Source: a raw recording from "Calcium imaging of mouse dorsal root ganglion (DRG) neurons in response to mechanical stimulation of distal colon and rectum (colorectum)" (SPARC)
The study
The authors remove mouse colorectum with its spinal nerves and T12 to S1 dorsal root ganglia (DRGs), keep them alive in 32–34°C Krebs solution, and record sensory neurons while stimulating the colorectum mechanically, then chemically.

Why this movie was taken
It is one of many recordings made to map which DRG neurons respond to colorectal stimuli, and was not chosen for what it shows. It films the L1 DRG of a male mouse, 18.1 weeks, zymosan group (treatment not described). VGLUT2 sensory neurons express GCaMP6f, brighter when calcium rises. Judging by the file name, the stimulus is probably graded distension (15 to 60 mmHg); onset times are not recorded. Only a small share of a ganglion's neurons serve the colon. Top: widefield fluorescence, reduced in size. Bottom: the same field, aligned, showing each spot's rise over its baseline relative to its surroundings (black none, white 6%), lightly smoothed; it hides field-wide changes, and focus shifts, movement or debris can light it up. Rings or crescents there during shifts are probably dust. The 175 frames span about 35 s, timed from this mouse's other recordings; one in 12 was kept, so brief events can be missed. Scale unknown.

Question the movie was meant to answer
Do any neurons in this ganglion change their calcium signal during the recording, and if so, which and when?

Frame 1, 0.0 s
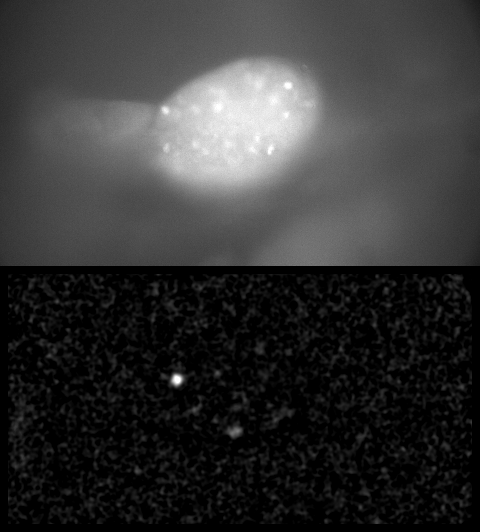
The L1 dorsal root ganglion holds the cell bodies of sensory neurons, each sending one axon branch to the periphery and another toward the spinal cord. Here it is an oval, densely packed body with a nerve trunk attached at one end. Colonic afferents in this ganglion normally run in the lumbar splanchnic pathway. Stretch of the gut wall opens mechanosensitive channels in their endings, and the resulting spikes can invade the soma, where voltage-gated calcium channels admit calcium that GCaMP6f reports. The probable distension series asks which few VGLUT2 neurons are driven this way.

Most of the ganglion appears quiet now. The scattered bright somata stand out in the raw image without a matching rise, so they probably differ in GCaMP6f expression, resting calcium or depth rather than activity. One soma-sized spot near the nerve-attached end is already well above its baseline, which suggests that a single neuron has raised calcium as the recording opens. A fainter, broader patch in the lower-middle ganglion could be a deeper, out-of-focus neuron.

The onset was not filmed, so ongoing spontaneous firing, an earlier stimulus or injury from dissection could each explain the raised signal. Focus or movement also remains possible; a smooth decay would favour calcium clearance.

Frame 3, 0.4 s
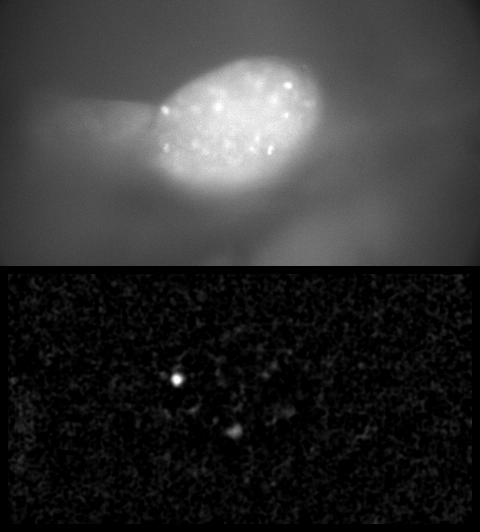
The neuron near the nerve-attached end is still holding raised calcium, with no visible decay or spread to its neighbours over 0.4 s. Its signal stays soma-sized and in the same place, so it is not single-frame noise. The interval is too short to separate continued firing from slow clearance: calcium transients in DRG somata often take a second or more to fall, as pumps and mitochondria remove the load and GCaMP6f releases its calcium. A modest fall could also be hidden if the signal is above the 6% display ceiling.

The weaker patch in the lower-middle ganglion persists too, which makes noise less likely there, but its blurred outline still fits either a deeper neuron or a slight focus difference from baseline. No other soma shows a clear new rise, so nothing yet indicates a newly recruited group of colonic afferents.

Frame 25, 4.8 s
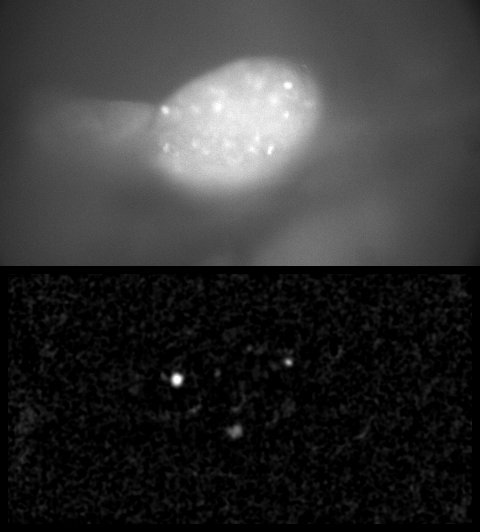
A second neuron, toward the end of the ganglion away from the nerve trunk, has probably raised its calcium. A compact spot there is barely above noise at 1.8 s, clear by 2.6 s, and still present at 4.8 s with only small fluctuations. A rise within about a second followed by a plateau fits repeated spikes, with each spike's calcium entry offsetting clearance. The spot is small, modest in size of rise and close to a very bright soma, so a slight shift of that cell could also produce it. A shared focus change is less likely, because most other somata stay quiet.

The neuron near the nerve trunk remains high without visible decay. More than four seconds of this argues against one brief transient and favours continued firing or persistently raised calcium, though the display ceiling could hide a partial fall. The lower-middle patch is also steady, so it gives no sign of a response. With no stimulus time, the newcomer cannot be called distension-evoked.

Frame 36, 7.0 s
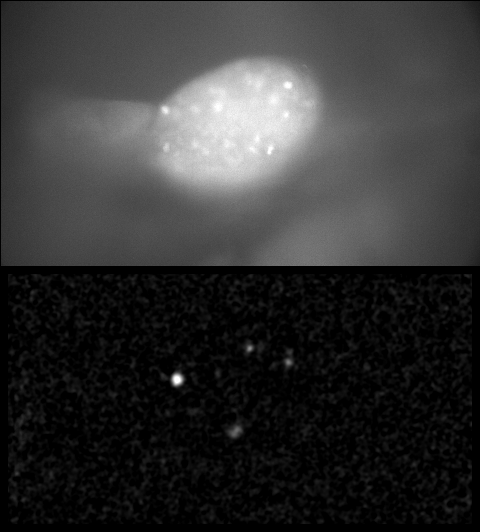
A third neuron, in the upper ganglion between the nerve end and the far end, has probably raised its calcium. Its spot lifts weakly from about 3.8 s, jumps between 5.6 and 6.2 s, is strongest around 6.2 to 6.6 s, and is perhaps slightly lower at 7.0 s. A jump within about 0.4 s that outlasts it by a second fits a burst of spikes added to sparse earlier firing: calcium enters quickly through voltage-gated channels, then pumps and buffers clear it more slowly. It overlies a modestly bright soma, which supports a cell source.

The ganglion also makes its first small displacement, at 6.0 to 6.4 s, together with that jump. A pressure step tugging on the nerves could produce both, but that is a guess, and the neuron's weak rise came earlier. The far-end neuron weakens over the same time, and its signal now smears toward the very bright soma beside it, so clearance and slight movement are both possible.

The lower-middle patch holds steady and the nerve-end neuron nearly so. The staggered rises argue against one shared focus change; they could reflect different stretch thresholds or independent spontaneous firing.

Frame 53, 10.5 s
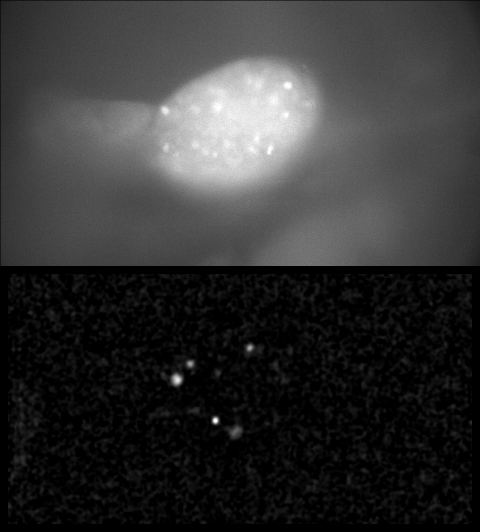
Two more neurons have probably raised their calcium and the upper neuron climbs to its highest level, while two active earlier are losing theirs. Beside the nerve-end neuron, a weak soma-sized signal appears by 7.6 s and strengthens unevenly to 10.5 s, as low-rate firing could do if calcium enters slightly faster than it is cleared. A small lower-middle source appears by about 8 s, dips at 9.3 s, then climbs to its strongest at 10.5 s, which suggests separate bursts. A bright point marks the same place in the raw image, and this place was weakly raised during the first second, so a small neuron is more likely than drifting debris.

The upper neuron does not clear after its jump; it keeps climbing to a peak near 9 s and then eases, so its firing went on well beyond a short burst. The nerve-end neuron has been sinking since about 7 s in the raw image, and has lost about a third of its rise by 10.5 s, which favours reduced firing with gradual clearance. The far-end neuron is down to roughly a third at 8.9 s and almost gone by 10.5 s, a smooth fall that fits clearance better than movement.

The ganglion returns to its starting position at 10.5 s, after about 4.5 s displaced. These changes therefore fell within one displaced period, but their separate time courses do not share one onset.

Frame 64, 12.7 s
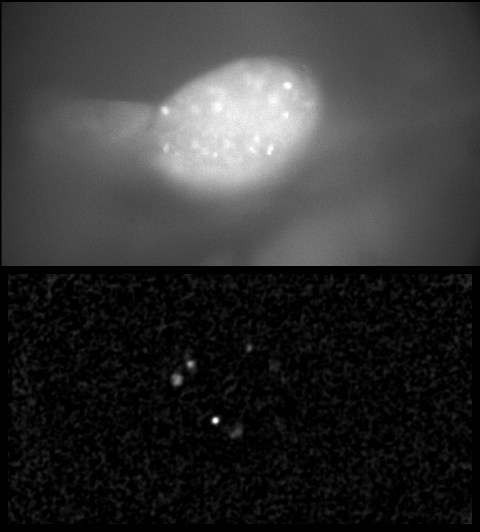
Two neurons are now clearing calcium while two others stay raised, so the ganglion shows no shared offset. The nerve-end neuron keeps declining, to roughly half the display range by 12.7 s, without moving or spreading. A fall that has now run for more than five seconds is far slower than GCaMP6f's own off-rate, so firing has probably tapered while pumps and mitochondria export the remaining load. The upper neuron falls mostly between 10.9 and 11.7 s and is down to about 40% of its peak at 12.7 s, still clear of background, so its firing has probably slowed rather than ended.

The nerve-end neuron's neighbour loses over a third of its signal by 11.9 s and regains most of it by 12.7 s. That is several times the frame-to-frame noise, so its firing probably paused and resumed. The small lower-middle source dips more weakly at the same time and recovers with it, while the static bright somata do not change. Its reversible dimming in one fixed place makes debris less plausible and a small neuron more so.

Both dips fall in the gap after the ganglion's return, and both recoveries come as it is displaced again at 12.5 s. Stretch-linked drive to these two neurons is therefore possible, though the nerve-end neuron does not follow it.

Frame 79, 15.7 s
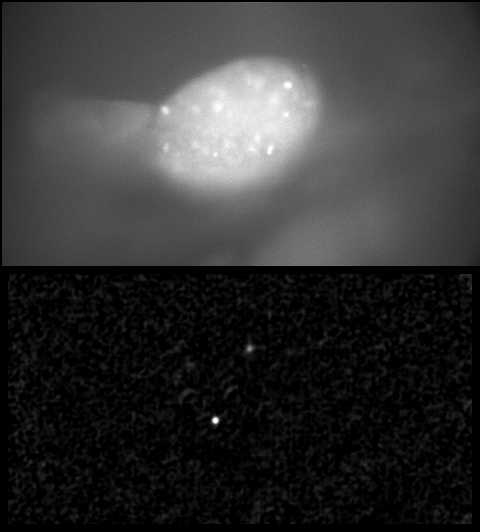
Three calcium signals are now returning to baseline together: the nerve-end neuron, its neighbour and the broad lower-middle patch. The first two fade steadily from 12.7 s to near background by 15.7 s, and the patch is essentially gone by about 14.9 s. Gradual loss over seconds fits firing that has stopped or slowed, leaving pumps and mitochondria to clear the calcium. The ganglion stays in its displaced position throughout, so these neurons fall quiet without any sign that a pull on the nerves was released. Adaptation or the end of spontaneous firing fits that better than a common stimulus offset. Faint dust crescents strengthen over the same period, so slight movement may contribute.

The upper neuron, in exactly the place that rose near 6 s, brightens again slowly from about 12.7 to 15.7 s, reaching about two-thirds of its first peak. It has probably resumed firing at a lower rate while the others clear. The small lower-middle source is also still rising until about 14.5 s, when it stands roughly 10% above its surroundings, and then begins to ease. Two neurons gaining calcium while three signals lose it points to separate firing histories rather than a field-wide change.

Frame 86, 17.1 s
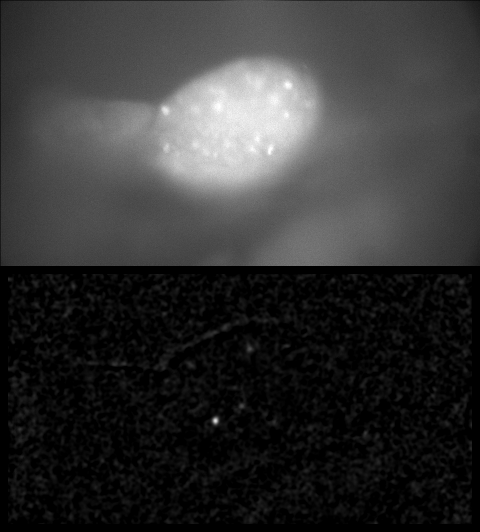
The ganglion and its nerve trunk jump back at 17.1 s, ending a displacement that began at about 12.5 s. From 16.9 s a thin line grows along the ganglion's upper margin, and by 17.1 s it also follows the trunk's edge. A tissue boundary lighting up this way fits movement rather than firing, and the dust crescents fade at the same moment. Release of the colon's pull through its nerves could cause this, but that is a guess.

The upper neuron had already dimmed from 15.7 to about 16.5 s, before the outline appeared, so calcium clearance after its second rise is plausible. The small lower-middle source was also sinking before the jump: its point in the raw image has weakened slowly since about 15 s, a fall that the display ceiling hides until 16.9 s. Its sharper drop at 17.1 s coincides with the movement, which also blurs the very bright soma for that one frame, so only that last part is in doubt. A slow fall starting earlier fits a small neuron whose firing has eased. A faint new spot nearby at 17.1 s is suspect because it arrives with the movement.

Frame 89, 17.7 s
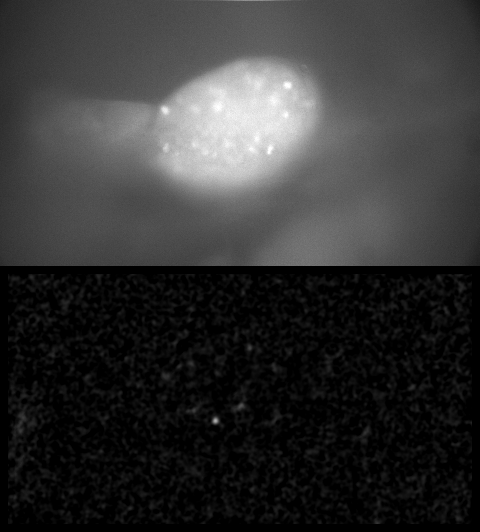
The ganglion stays where it landed at 17.1 s, close to its position at the start, so that jump was a lasting return and not a passing wobble. Only the outline along its margin and trunk was brief: it is gone by 17.3 s. Faint smears with a different orientation from the earlier crescents appear, as expected when tissue moves to a new place over fixed dust.

The small lower-middle source keeps fading in place through 17.7 s, after the outline has vanished and with the very bright soma sharp again. That gradual fall supports a small neuron whose firing has slowed while pumps clear its calcium, better than defocus of stuck debris. The upper neuron also ends fainter, consistent with continued clearance after its second rise.

The faint spot that appeared nearby at 17.1 s outlasts the outline and is slightly stronger, so the edge displacement alone does not explain it. Its smeared, irregular shape resembles the dust marks more than a soma, so a newly active neuron is only a possibility.

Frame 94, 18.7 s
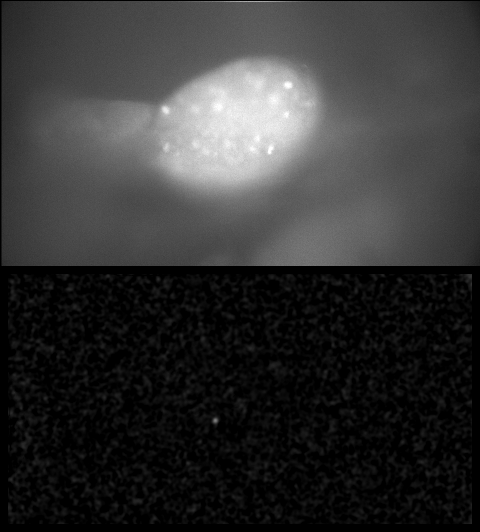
The ganglion is settling toward rest, with the small lower-middle source the last clear signal. It keeps fading slowly from 17.7 to 18.7 s without moving or spreading, as expected if a small neuron fires less and pumps export its remaining calcium. The upper neuron merges into background by about 18.3 s, completing its second decline.

The smeared spots near the small source hold until 18.5 s, then vanish together at 18.7 s, just as the whole image is realigned by a small step. Calcium clearance would not stop so abruptly in several places, so the possible new neuron I noted at 17.7 s was almost certainly dust. The small source survives that step, so it belongs to the tissue, though stuck debris is still not excluded.

The nerve-end neuron, its neighbour and the broad patch do not return when the dust artefacts disappear. That favours real calcium clearance over sideways displacement as the cause of their earlier loss, although a focus change could still contribute.

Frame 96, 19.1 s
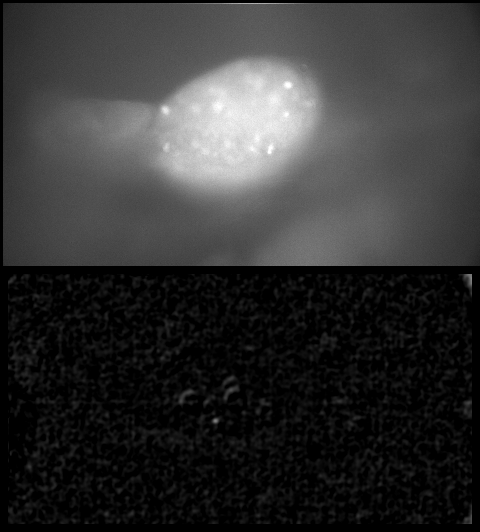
No neuron visibly starts to respond over these 0.4 s; instead the whole ganglion is displaced again, for the third time. The shift began at 18.7 s, is nearly complete at 18.9 s and holds at 19.1 s, and crescents reappear and sharpen over the ganglion as it moves. Curved, paired outlines that come and go with the shift fit dust fixed to the optics, not calcium in round somata. A pressure step tugging the nerves could displace the ganglion, as could colon movement or bath flow. The earlier displacements each lasted about 4.5 s and ended abruptly, which suits an imposed step better than a wandering bath current, but this movie does not report pressure.

The small lower-middle source stays in place in the tissue at nearly the same strength, so its slow fade is not measurable over this interval. Residual calcium in a small neuron would behave this way, though so would debris stuck to the ganglion. The nerve-end neuron, its neighbour and the upper neuron remain at or near background, so this shift, whatever its cause, has not so far been accompanied by visible renewed firing in them.

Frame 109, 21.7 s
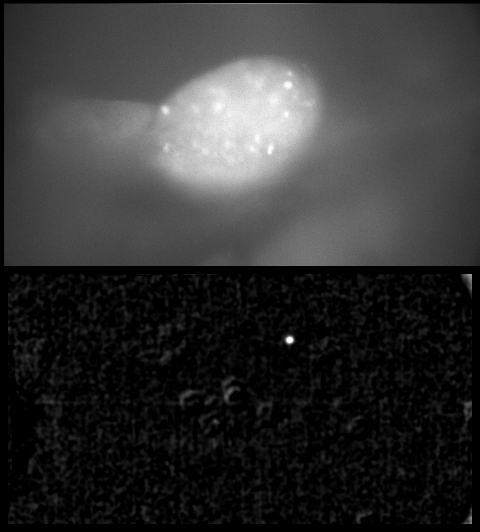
A new neuron near the far end of the ganglion, between the very bright soma and the ganglion's margin, raises its calcium in the clearest response so far. It is at background at 19.5 s, faint at 19.9 s, strong by 20.5 s and at the display ceiling from about 20.9 s, while its point in the raw image climbs until about 21.7 s, to roughly 13% above its resting contrast. A climb over about two seconds fits a train of spikes whose calcium entry outpaces clearance. Its bright neighbour looks unchanged, so movement is an unlikely cause.

This is not the far-end neuron that was active near 4.8 s. That cell lies on the other side of the very bright soma, toward the middle of the ganglion, and stays at background now. From here, 'the far-end neuron' means the new, outer cell.

Its rise starts about a second after the third displacement began, and no other soma joins it. It could be a higher-threshold colonic afferent, silent during the two smaller displacements, or a spontaneously firing cell. The small lower-middle source fades to a weak trace by 21.7 s, consistent with nearly finished clearance, though the slowly strengthening dust crescents blur its end.

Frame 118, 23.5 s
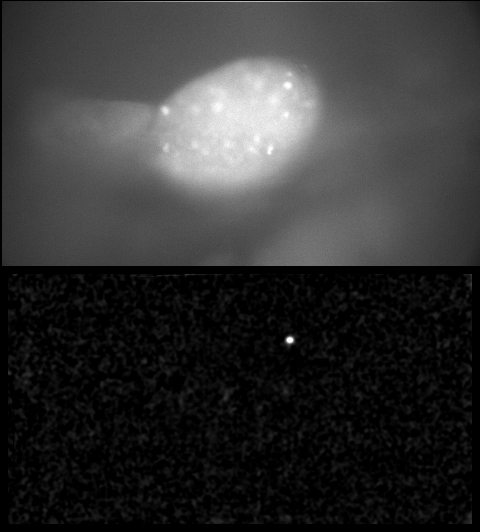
The far-end neuron crests and then holds its calcium high from 21.7 to 23.5 s, and remains the only clear signal in the ganglion. In the raw image its point peaks near 21.9 s and loses only a few percent of its rise by 23.3 s. A plateau now lasting more than 2.5 s is long for a brief burst, so continued spiking, with entry almost matching clearance, is the likelier cause.

The ganglion also moves back toward its earlier position between 23.3 and 23.5 s, after nearly 5 s displaced, and the dust crescents vanish at that step. The neuron's spot survives the step in the same place in the tissue, which strengthens the case for a real calcium rise.

With the crescents gone, the small lower-middle source is at most a faint trace, which supports its loss before this shift. The nerve-end and upper neurons are still at background, so the far-end neuron is active without them. It started after this displacement began and stayed high until it ended, which fits stretch drive with a higher threshold. One coincidence cannot exclude independent firing.

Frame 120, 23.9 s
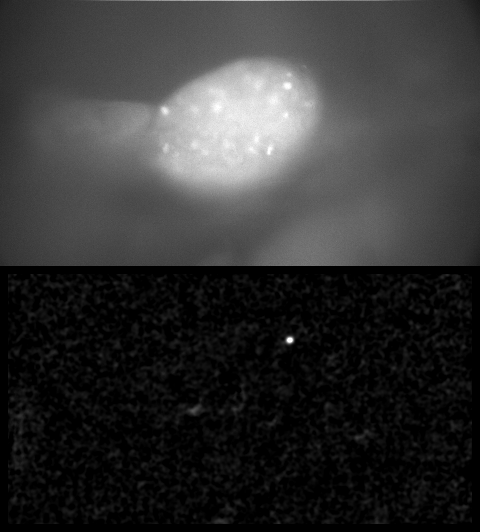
The far-end neuron has begun to lose calcium, although it remains the only convincing active cell. Its spot still fills the display ceiling, but its point in the raw image is visibly duller, with roughly a fifth of its rise gone by 23.9 s. The fall starts as the ganglion returns, at 23.5 to 23.7 s, and the spot keeps the same place in the tissue. Firing that slows when a pull on the colon or its nerves is released would look like this, and so would adaptation that happens to coincide; pumps and mitochondria then clear more calcium than spikes supply.

A faint, slanted smear appears in the lower ganglion toward the nerve end at that same step and is little changed at 23.9 s. It lies near a modestly bright soma, so a weak calcium rise there cannot be fully excluded. However, a similar smear appears simultaneously outside the ganglion, where no DRG soma should lie, so shifted dust is much more likely. No second neuron has therefore clearly joined, and the nerve-end and upper neurons remain at background.

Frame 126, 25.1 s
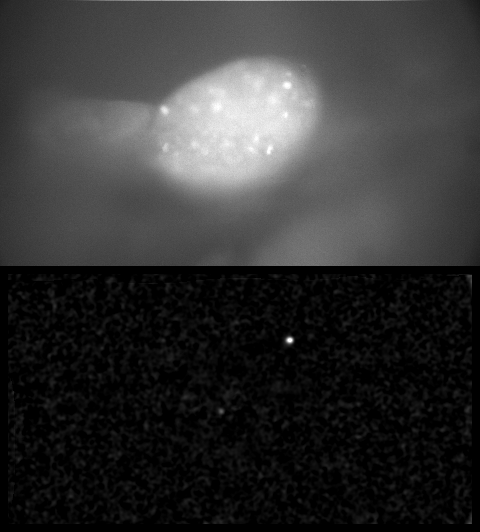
The far-end neuron keeps clearing calcium: its point in the raw image dims steadily, and about a third of its rise is gone by 25.1 s, although the display panel still looks full. The very bright soma beside it is unchanged, so defocus is unlikely. A fall this slow fits firing that is tapering off, with pumps and mitochondria steadily removing a large load.

A small, weak point emerges in the lower-middle ganglion at 24.9 s and stands alone at 25.1 s. It is not the small source that faded earlier, because it lies about two spot-widths away. It survives the realignment at 25.1 s while the slanted smears inside and outside the ganglion fade, which supports those as dust and ties the point to the tissue. A soma at exactly this place fires repeated, much larger transients in this ganglion's mucosal-shear recording of the same plane, so a second small neuron with a weak calcium rise is the likely source. Its rise here is only about 2 to 3%. The other earlier responders remain at background.

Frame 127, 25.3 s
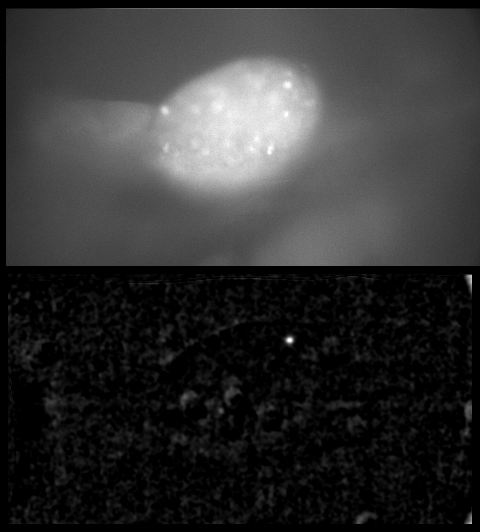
The ganglion jerks to a new position within 0.2 s, and no further neuron visibly begins to respond. This is the fourth displacement and the largest, about 6% of the ganglion's length, while the somata keep their positions relative to one another. A faint line appears along the upper margin, and rounded crescents light up inside the ganglion and at the field's edge, as expected from displaced tissue and fixed dust rather than calcium entry. Regularly spaced displacements that grow each time are what rising pressure steps, pulling through the attached nerves, should produce. In earlier work with a related preparation the colorectum was distended in four 5-second steps from 15 to 60 mmHg [PMC6513768], so this is probably the top step.

The far-end neuron keeps its compact signal through the jump, and its slow decline neither reverses nor speeds up at once. The weak lower-middle point also stays in place in the tissue, which again argues against dust on the optics and for a small neuron. It had appeared before the jerk, so the jerk did not start it.

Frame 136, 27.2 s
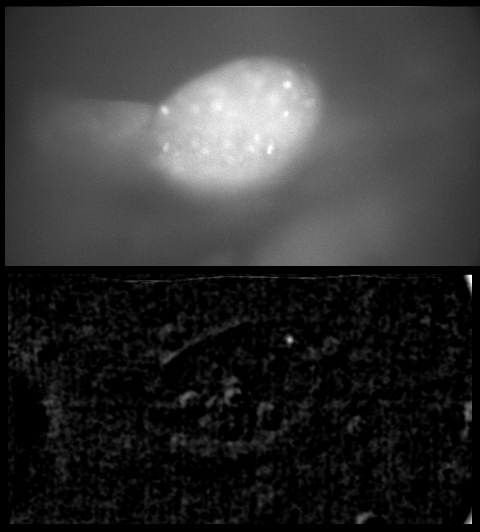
The far-end neuron keeps clearing its calcium, and the largest displacement does not drive it again. Its signal drops below the display ceiling after about 25.5 s and weakens through 26.6 and 27.0 s, while the raw image shows this is the continuation of a smooth fall that began near 23.5 s. By 27.2 s it has lost well over half its rise. A slow fall in one fixed soma-sized spot fits slowed or stopped firing, with pumps and mitochondria removing calcium faster than spikes supply it. The very bright soma beside it dims slightly while displaced, so defocus may contribute a little.

The ganglion holds its new position: its upper outline strengthens by 25.7 s and persists, along with the dust crescents. A sustained pull on the nerves is likely. A higher-threshold stretch afferent should fire at least as hard under a stronger pull, so this neuron's silence weakens that reading unless it has adapted.

The weak lower-middle point fades by about 26.6 s and is lost among the crescents, which fits a brief, weak calcium rise. No other neuron convincingly joins.

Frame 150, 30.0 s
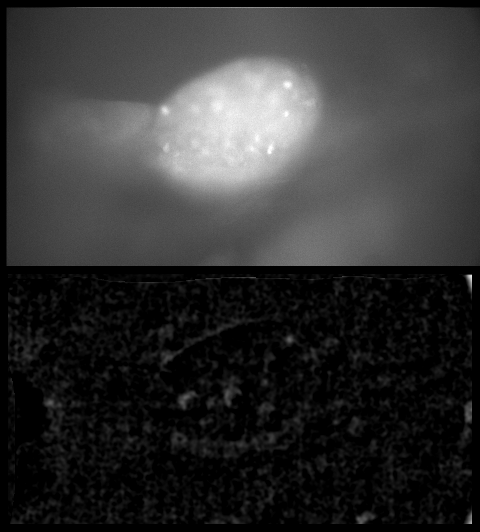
The far-end neuron keeps clearing its calcium, and no other neuron convincingly takes over. Its spot weakens in place, levels briefly around 28.6 to 29.4 s, and is only modestly above its surroundings by 30.0 s. The whole decline has now lasted more than six seconds, far slower than GCaMP6f's own off-rate. Firing has therefore probably tapered rather than stopped at once, while pumps and mitochondria remove a large load, much as in the nerve-end neuron earlier.

The ganglion stays displaced through this part of the decline: its upper outline and the dust crescents hold nearly steady to 29.6 s, and the outline is only slightly weaker at 30.0 s. Because the neuron fades while these movement signs barely change, ongoing defocus is a weaker explanation than clearance.

The decline was under way about two seconds before the 25.3 s jerk, so the jerk did not cause it. It began when the ganglion returned from its third displacement, which leaves the end of that pull, adaptation or the end of a spontaneous burst as the main candidates.

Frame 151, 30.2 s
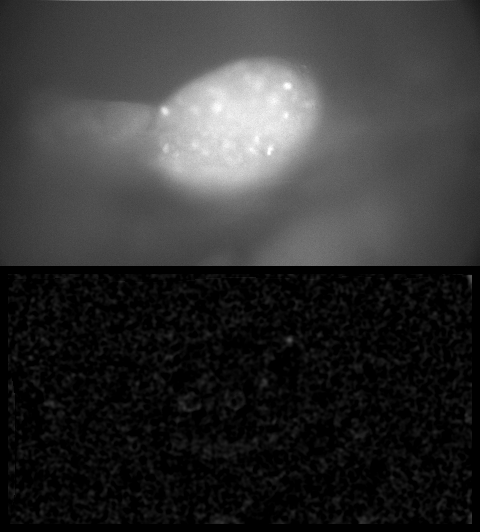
The ganglion drops back to its earlier position within 0.2 s, ending the displacement that began with the 25.3 s jerk. The outline along the upper edge vanishes, and the strong crescents shrink to faint rings, as expected of dust on the optics. The displacement lasted about 5 s, like the three smaller ones before it, each 4.5 to 5 s long and starting about 6.4 s apart. Four growing steps of this length match the graded distension of 15 to 60 mmHg used in a related preparation [PMC6513768], so pressure pulling on the nerves is now the best explanation, and bath flow or handling a poor one.

The far-end neuron keeps a small, weak signal in the same place through the jump. Because this survives when the movement signs collapse, it is probably leftover calcium still being pumped out, and the preceding decline is better explained by clearance than by the displaced position. Any further fall in 0.2 s is too small to measure. No other soma clearly rises: a faint patch in the mid-ganglion is barely above flicker. If this was the end of the strongest distension, none of the visible neurons was recruited by it.

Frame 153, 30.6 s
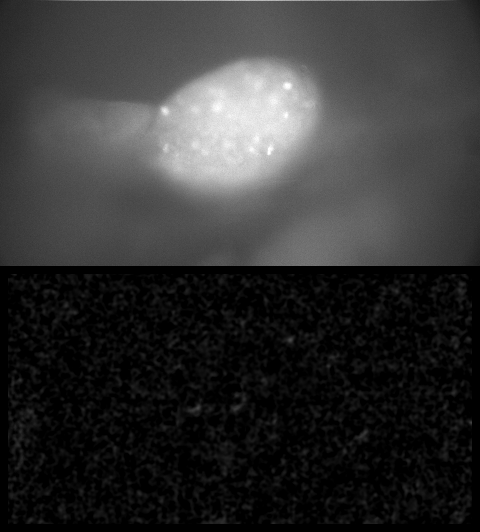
The ganglion is close to rest, with the far-end neuron carrying the only cell-like signal. Its residue is weak and slightly fainter by 30.6 s, in the same place in the tissue. That fits the tail of calcium clearance: once firing has stopped or slowed, pumps and mitochondria remove the last of the load more slowly as calcium nears its resting level. The fall over 0.4 s is hardly larger than the flicker, so it cannot be timed.

No new neuron responds. The two faint rings inside the ganglion turn into short crescents at 30.4 s, and a similar smear appears at that moment outside the ganglion, where no DRG soma should lie. This fits fixed dust revealed by another small shift as the tissue settles. The mid-ganglion patch noted at 30.2 s has faded into the background, so it gives no evidence of firing. The upper outline has not returned, so the ganglion has not gone back to its displaced position.

